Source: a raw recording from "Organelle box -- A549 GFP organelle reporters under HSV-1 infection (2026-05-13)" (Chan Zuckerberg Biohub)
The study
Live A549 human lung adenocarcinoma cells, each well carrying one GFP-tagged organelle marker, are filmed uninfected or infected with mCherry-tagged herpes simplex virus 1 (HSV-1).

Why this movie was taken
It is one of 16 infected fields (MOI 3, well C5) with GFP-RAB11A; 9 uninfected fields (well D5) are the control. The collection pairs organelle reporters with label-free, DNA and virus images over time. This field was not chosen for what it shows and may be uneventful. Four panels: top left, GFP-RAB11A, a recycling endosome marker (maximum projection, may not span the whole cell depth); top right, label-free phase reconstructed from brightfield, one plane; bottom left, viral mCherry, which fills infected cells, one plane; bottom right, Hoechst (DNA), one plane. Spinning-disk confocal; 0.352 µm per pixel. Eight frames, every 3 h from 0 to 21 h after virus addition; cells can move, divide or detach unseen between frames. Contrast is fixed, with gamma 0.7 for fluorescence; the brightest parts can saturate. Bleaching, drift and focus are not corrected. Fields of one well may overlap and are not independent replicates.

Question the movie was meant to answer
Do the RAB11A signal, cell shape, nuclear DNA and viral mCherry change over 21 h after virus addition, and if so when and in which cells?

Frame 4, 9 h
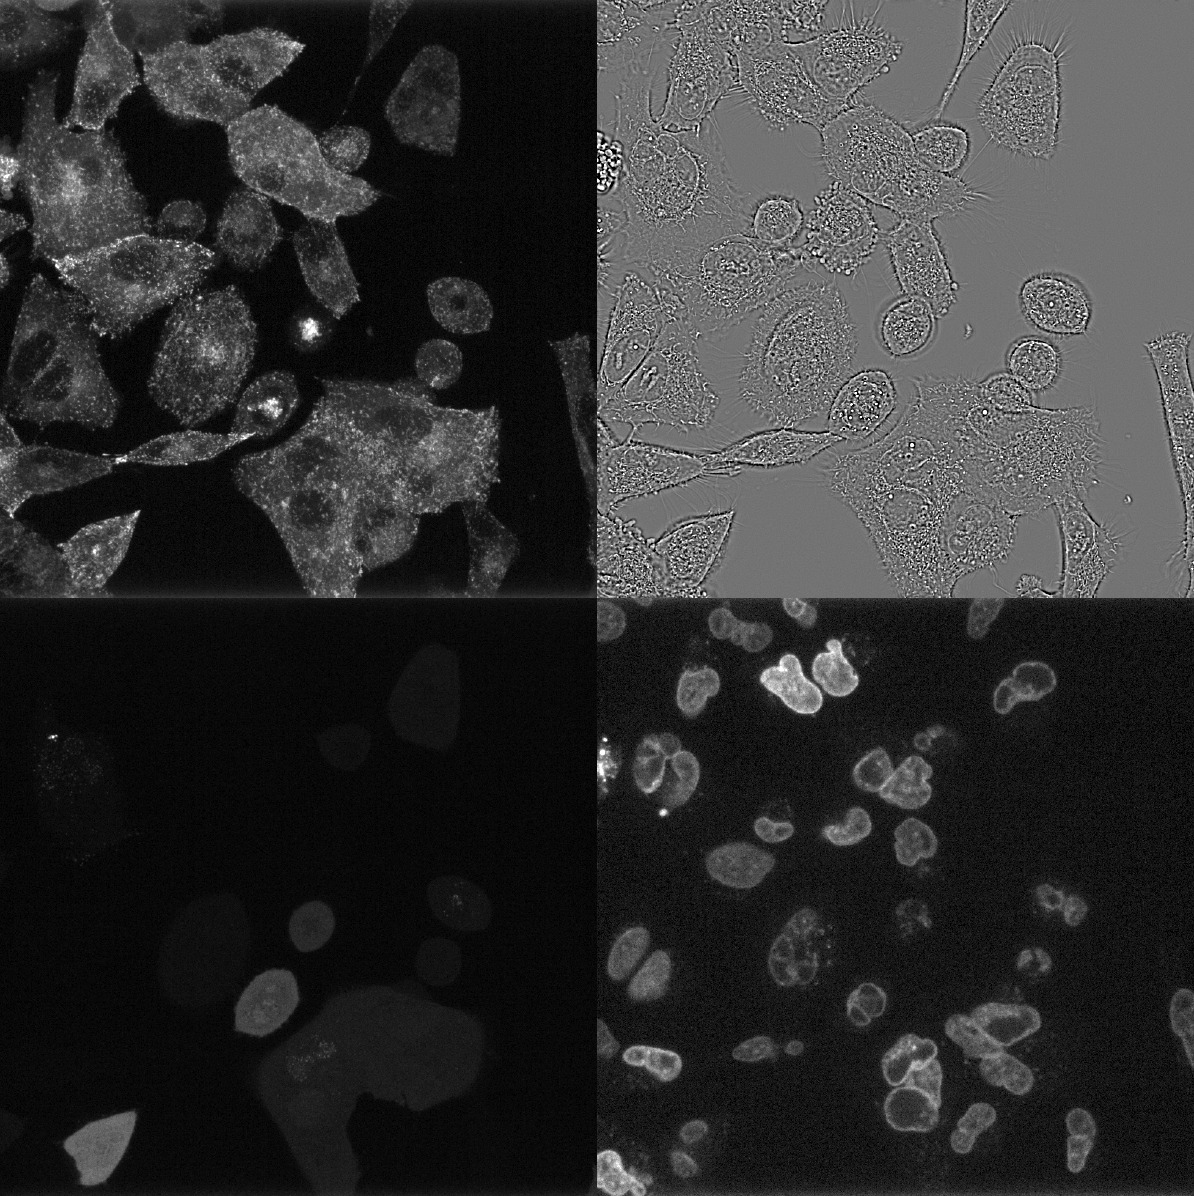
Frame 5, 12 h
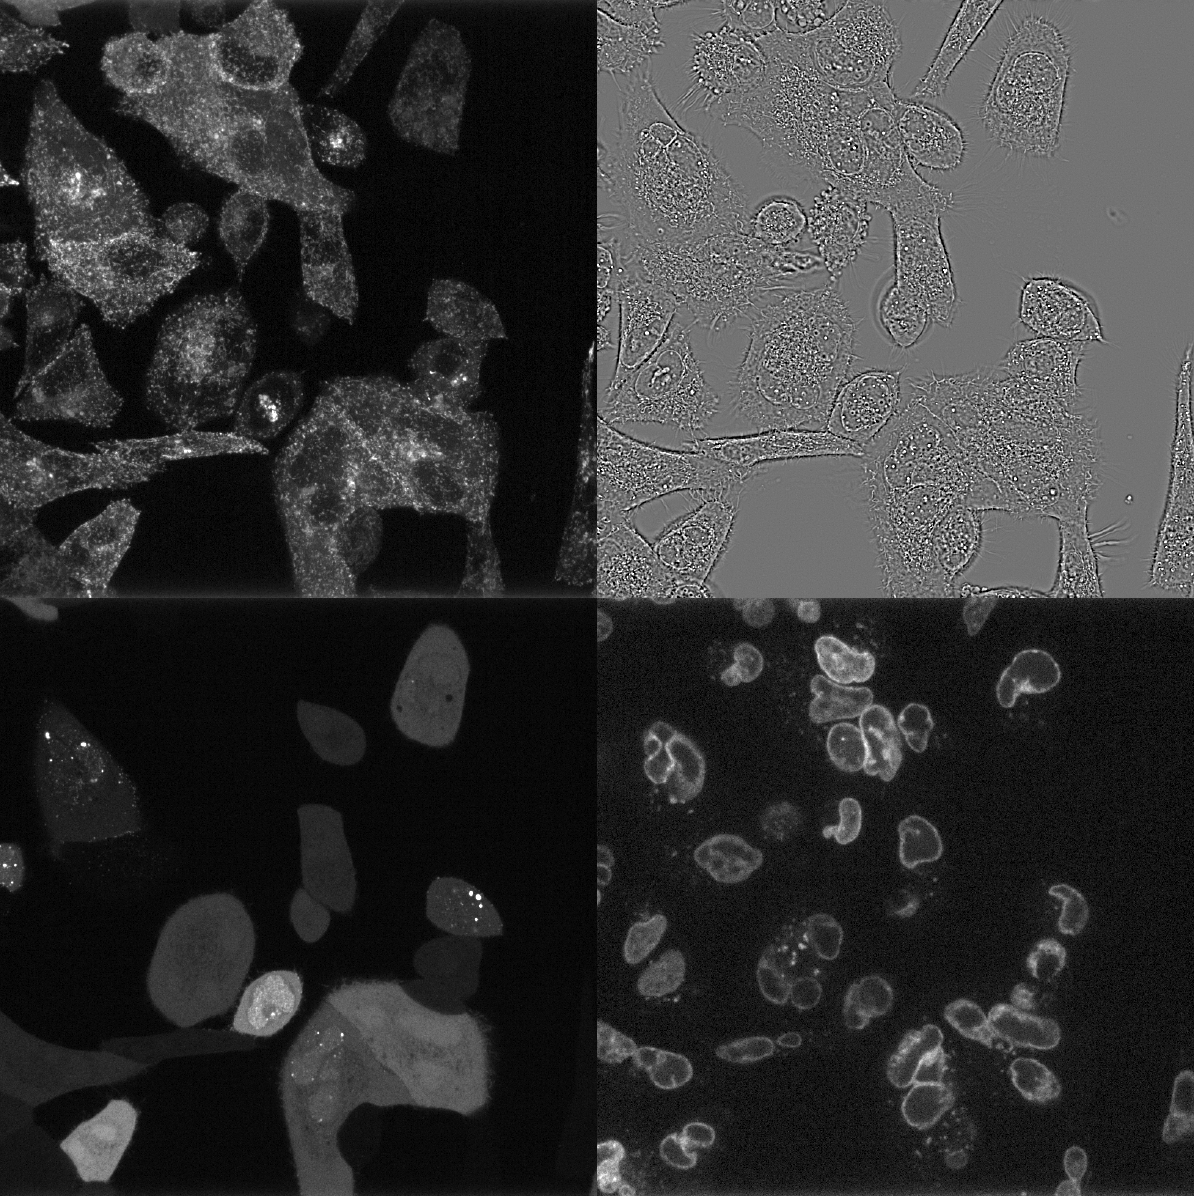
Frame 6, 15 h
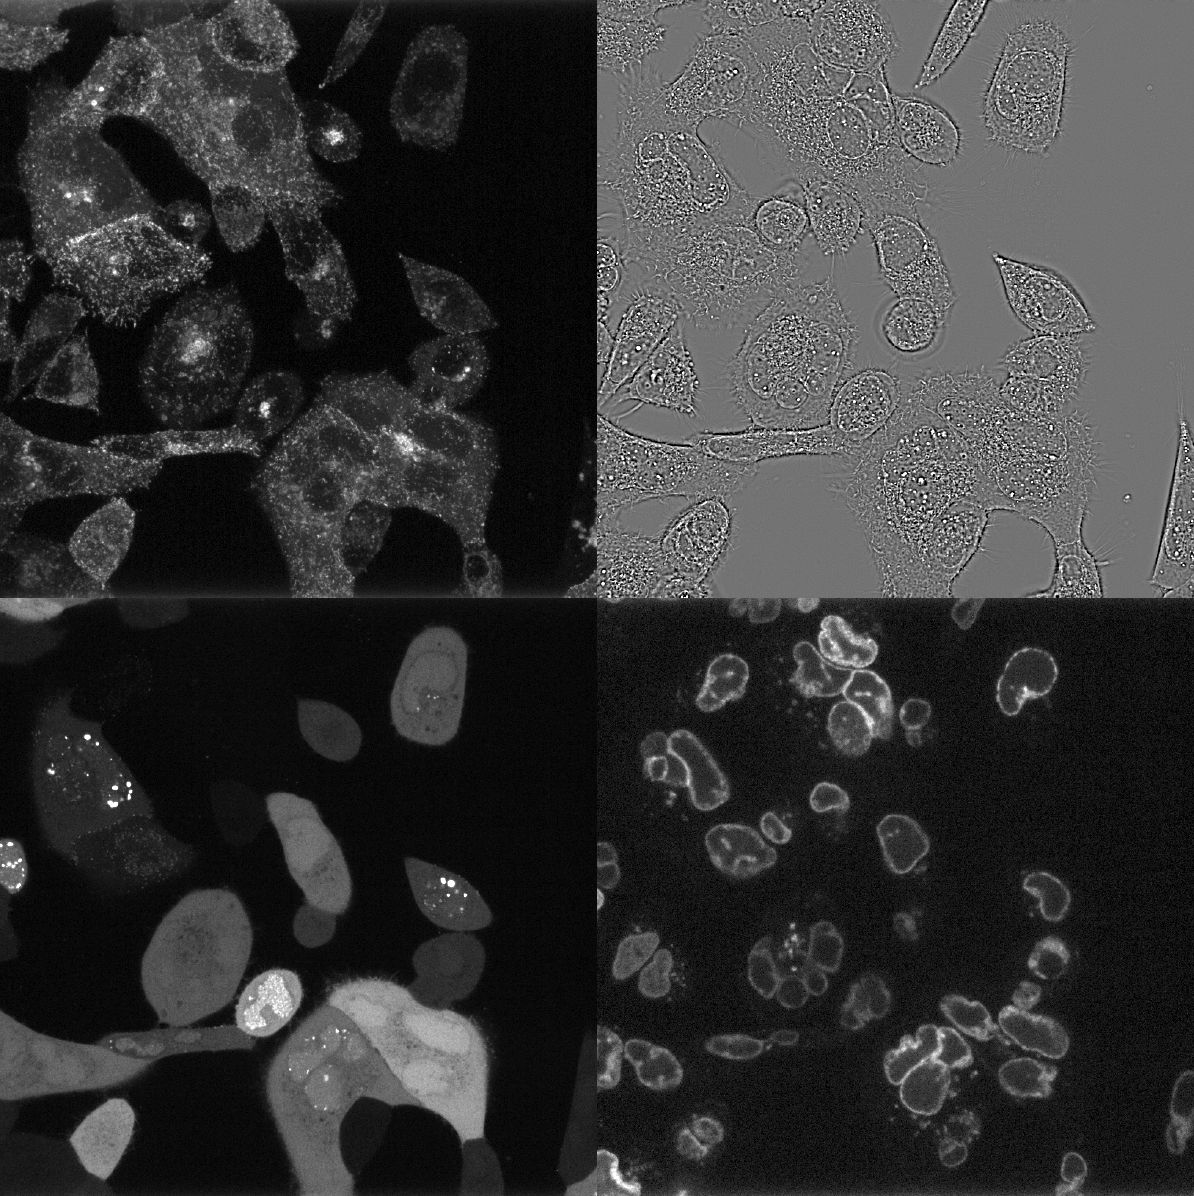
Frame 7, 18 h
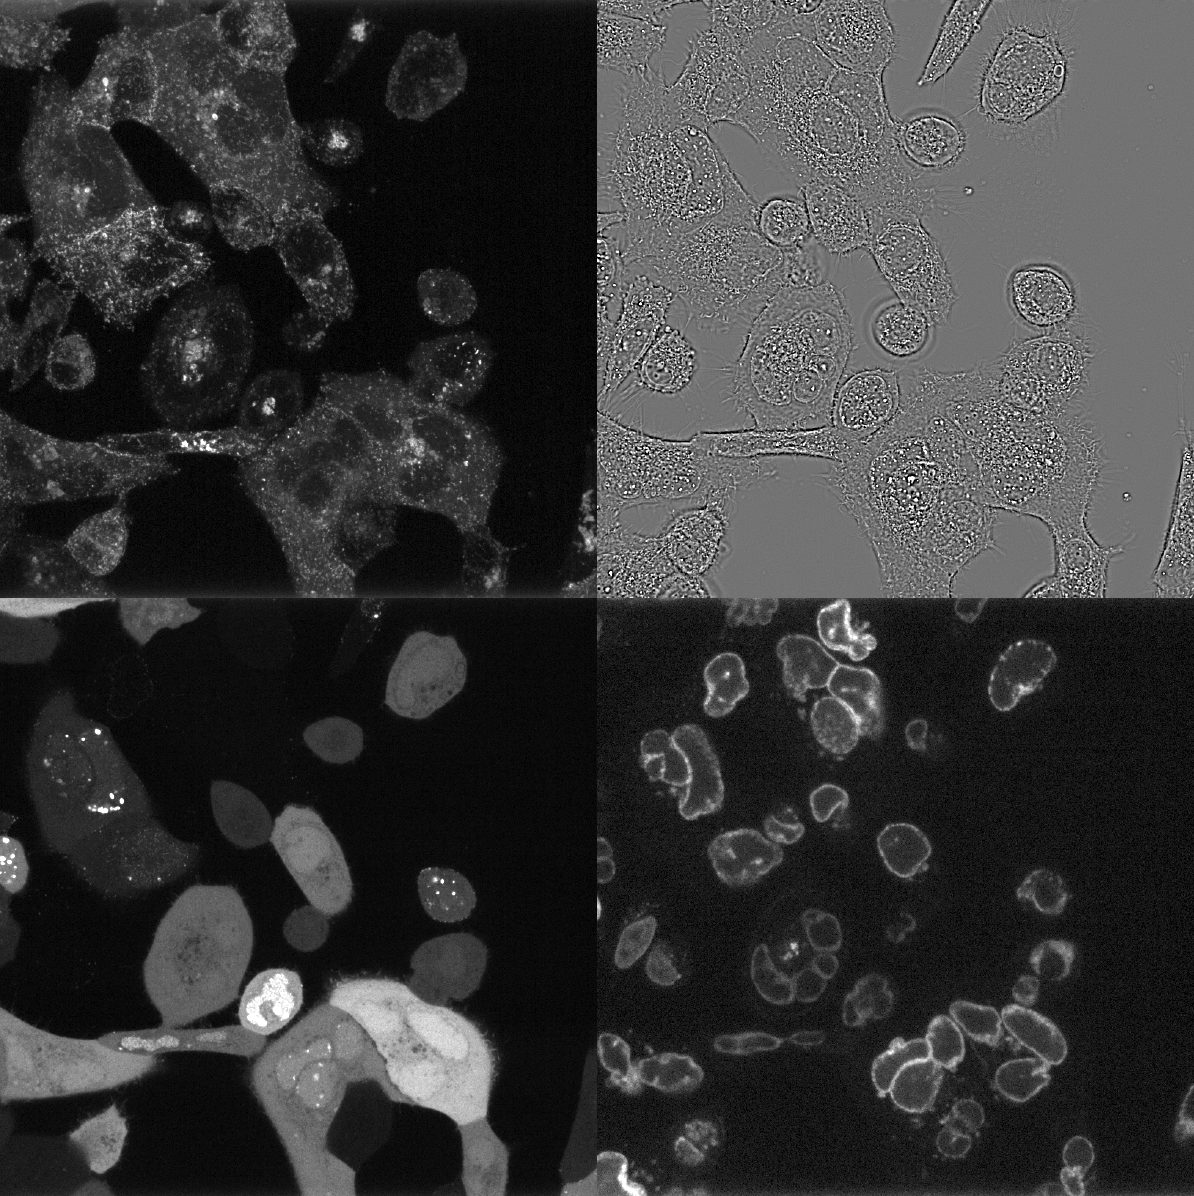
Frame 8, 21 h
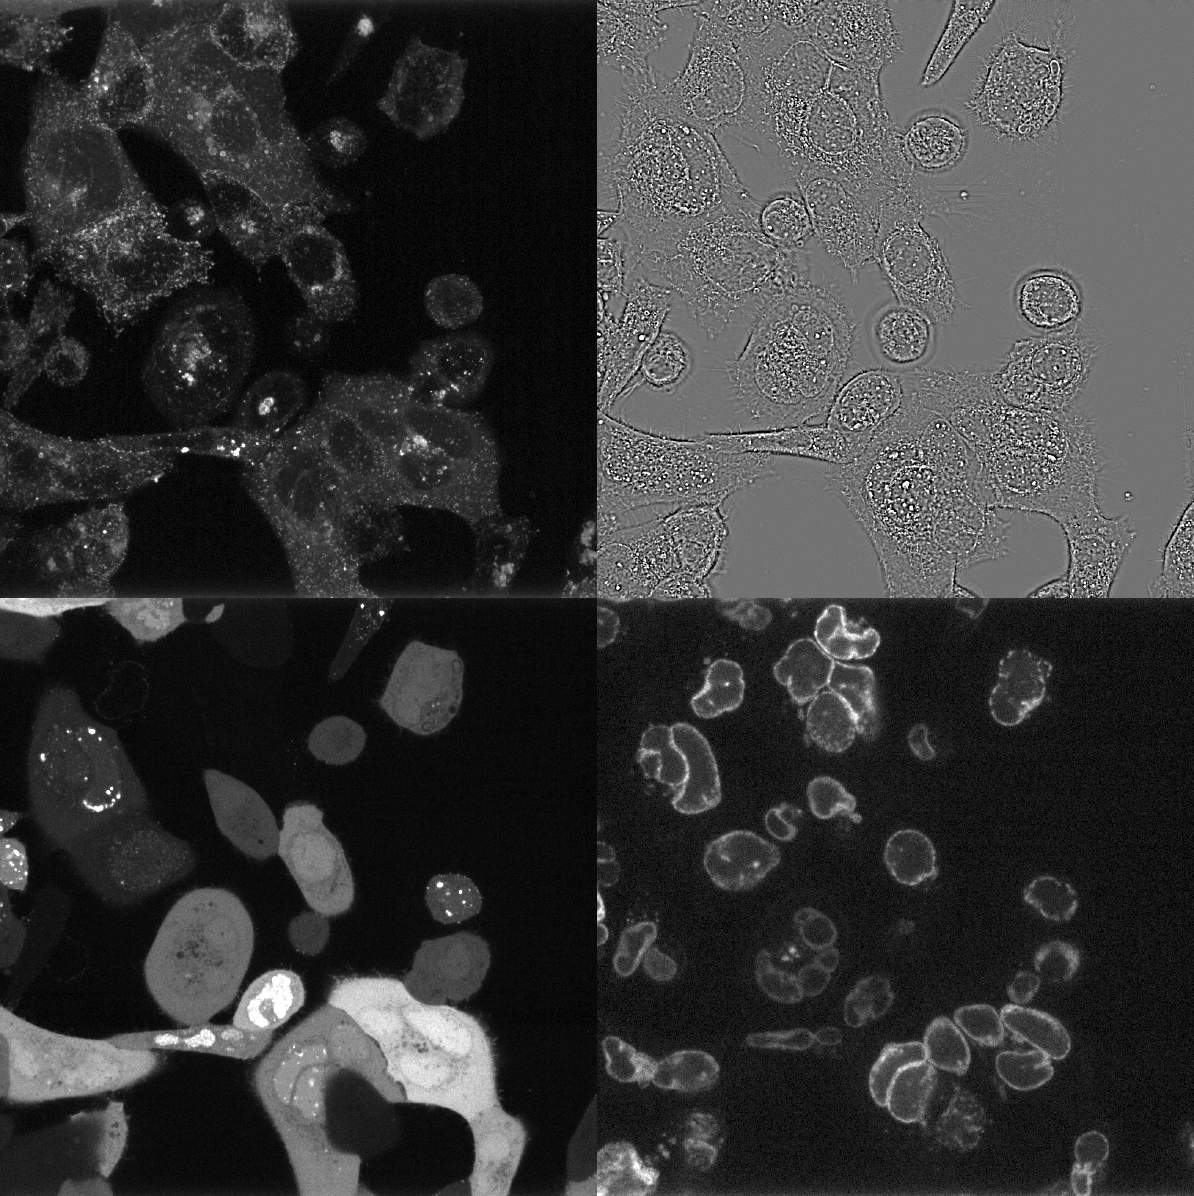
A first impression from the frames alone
Several distinct mCherry patterns coexist and mostly persist cell by cell: smooth fill, granular nuclear pool, bright foci with weak fill, thin nuclear outline. Seen: some cells fill smoothly with mCherry and never show a bright granular nuclear pool (large oval, elongated). The compact cell and spindle cell concentrate granular mCherry over their nuclei. The large upper-left cell stays weakly filled but carries very bright foci. Two nearly negative cells show only a nuclear outline. Bright fill can occur without granules, and foci can occur with little fill, so the patterns do not form one simple dose series. Known: free mCherry should fill cytoplasm and nucleus, whereas HSV-1 capsid or tegument fusions mark nuclear assembly sites and puncta. Inference: the reporter may be a fusion product whose location depends on viral stage, may be partly cleaved to free mCherry, or the stock may contain more than one reporter genotype. Aggregates and acid-resistant lysosomal mCherry remain alternatives.

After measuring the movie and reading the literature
Viral red label takes different forms cell by cell
In four filmed fields of one well of cells infected with red-labelled herpes virus, 26 of 63 followed nuclei stayed evenly red from 12 to 21 hours and 10 kept bright red grains throughout; the grains look like a tagged virus-shell protein, but what the label is and why cells differ were not tested.

What the red label is, and why cells differ, could not be tested here: the record does not name the construct, and there is no blot, capsid stain, LAMP1 stain, z-stack or stock sequence. What follows is what can be seen.

The viral red label is not one uniform fill. In the main field an oval, an upper-right and a right-sheet cell fill evenly; a compact and a spindle cell have granular nuclei; a large upper-left cell has strong foci on weak fill. These patterns recur in 3 of 3 other infected fields from the same well and are absent in 2 of 2 uninfected fields.

Over four fields, fill is first scored at 6 h (9 nuclei, none focal). Foci appear at 9 h (16 of 70 filled nuclei) and reach 42 of 137 at 21 h. Of 63 nuclei linked from 12 to 21 h, 26 stayed smooth and 10 stayed focal; 2 stayed negative and 25 changed. Several nuclei share cells, and a few links are doubtful. So persistence is common but far from universal.

The claim that the patterns are no dose series is only partly upheld. Foci correlate weakly with fill at 12 and 15 h (0.24, 0.23) but not at 21 h (-0.13), when bright fill may hide foci from the detector. Focal cells are fuller up to 15 h and less full at 21 h.

Two corrections. The upper-left cell's foci lie inside its nuclei, which argues against lysosomes in that cell; across fields, however, most late spots fall outside nuclear masks. Only 1 of 2 'nuclear outlines' follows the Hoechst rim, at 18 and 21 h but not 15 h.

By resemblance, granular and aggregated nuclei match published fluorescent VP26 viruses, and fill beside nuclear VP26-mRFP is known from deliberate two-virus labelling. I infer a capsid-type fusion plus a diffusible pool. Mixed stock and one fusion virus with uneven late progress are near level. For mixture, 15 of 26 lasting smooth nuclei have marginated chromatin beyond the control 95th percentile, and non-fluorescent revertants are known. Against it, all 16 focal nuclei at 9 h also had fill, focal nuclei are larger and slightly more marginated, and smooth-to-focal steps outnumber the reverse 32 to 13, although 9 losses exceeded 4 gains at 15-18 h.

mCherry is a single plane, so projection did not create this, but missed foci, saturation, downscaling and 3 h gaps can inflate the smooth class. In these four fields, whole-cell red intensity should not be read as one measure of viral stage.

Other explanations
1. One fusion virus; cells differ in late progress or in tag aggregation (about 40%). For: 32 smooth-to-focal against 13 focal-to-smooth steps; focal nuclei larger (1784 vs 1122 px at 21 h) and slightly more marginated at 12, 15 and 21 h (1.19 vs 1.06, 1.07 vs 1.00, 1.06 vs 1.00); fill-foci correlation at 12-15 h; published dependence of VP26 aggregation on cell type and stage. Against: 15 of 26 lasting smooth nuclei with marginated chromatin; at 15-18 h losses of foci (9) exceeded gains (4).
2. One fusion virus with variable cleavage to free mCherry (about 10%). Untested.
3. Lysosomal or autophagic mCherry as main cause (about 6%). Against: in the upper-left cell the foci are inside nuclei. For: 0.71 of all spots at 21 h fall outside the nuclear mask. No LAMP1 stain.
4. Focus, saturation, detector or bleed-through as the whole cause (about 4%). mCherry is a single plane, not a projection or average, so projection cannot create the patterns; but one plane can miss foci and so inflate the smooth class, and a grazing plane could change an outline into speckle. Downscaling, gamma 0.7 and saturation (0.33% of mCherry pixels in the main field at 21 h) can hide granules in the brightest cells. Controls are clean and neighbours in one plane differ.
Rim dots: incoming labelled capsids, egressing capsids or an envelope-associated fusion cannot be separated.

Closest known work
Nearest, PMC3432071 (opened): HSV-1 with fluorescent VP26; nuclei classed none, single, grainy, aggregated over 4-12 h; aggregation depends on tag, cell type and stage; mRFP-VP26 aggregates least. Same: granular and aggregate nuclear patterns. Differs: fixed cells, known constructs. Left as new: only that, in live A549 with this undocumented stock, lasting smooth-fill nuclei coexist with granular ones up to 21 h.
PMC3116869 (opened): two pseudorabies viruses, VP26-mRFP marking nuclei and puncta, dTomato filling cells. Same: both red patterns side by side. Differs: deliberate two-virus design, neurons.
PMC5977239 (opened): HSV-2 VP26-mNeonGreen; notes earlier constructs that reverted to non-fluorescent virus.
PMC4664988 (opened): review of fluorescent fusions; capsid-protein aggregates depend on expression and dimerization; recombination between fluorescent protein genes.
PMC7948757 (opened): reporter HSV-1 stages vary between cells at one time; gC-mCherry is juxtanuclear, unlike here.
PMC4810564, PMC9241892, PMC6570482: not opened, search abstracts only.

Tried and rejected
First nuclear segmentation was too generous (nuclei 0.5-0.8 of filled area) and was discarded; a check uses the mask viewed in a check, which still splits or truncates lobed nuclei. Fixed order through all patterns: not found. Independence of fill and foci, expected for two unrelated genomes: not met at 9 h (16/16 focal nuclei filled), against the simplest mixture. Lack of dose relation: not met at 12-15 h. Global nuclear enrichment of spots: not found after 9 h. Early stage as the whole reason for smooth nuclei: insufficient (15/26 marginated), though focal nuclei are slightly more marginated. Rim profile failed part-way in a check and was repeated; no rim peak at 15 h. The foci detector picks up the compact and upper-left cells but was not scored against hand labels; its threshold rises with fill.

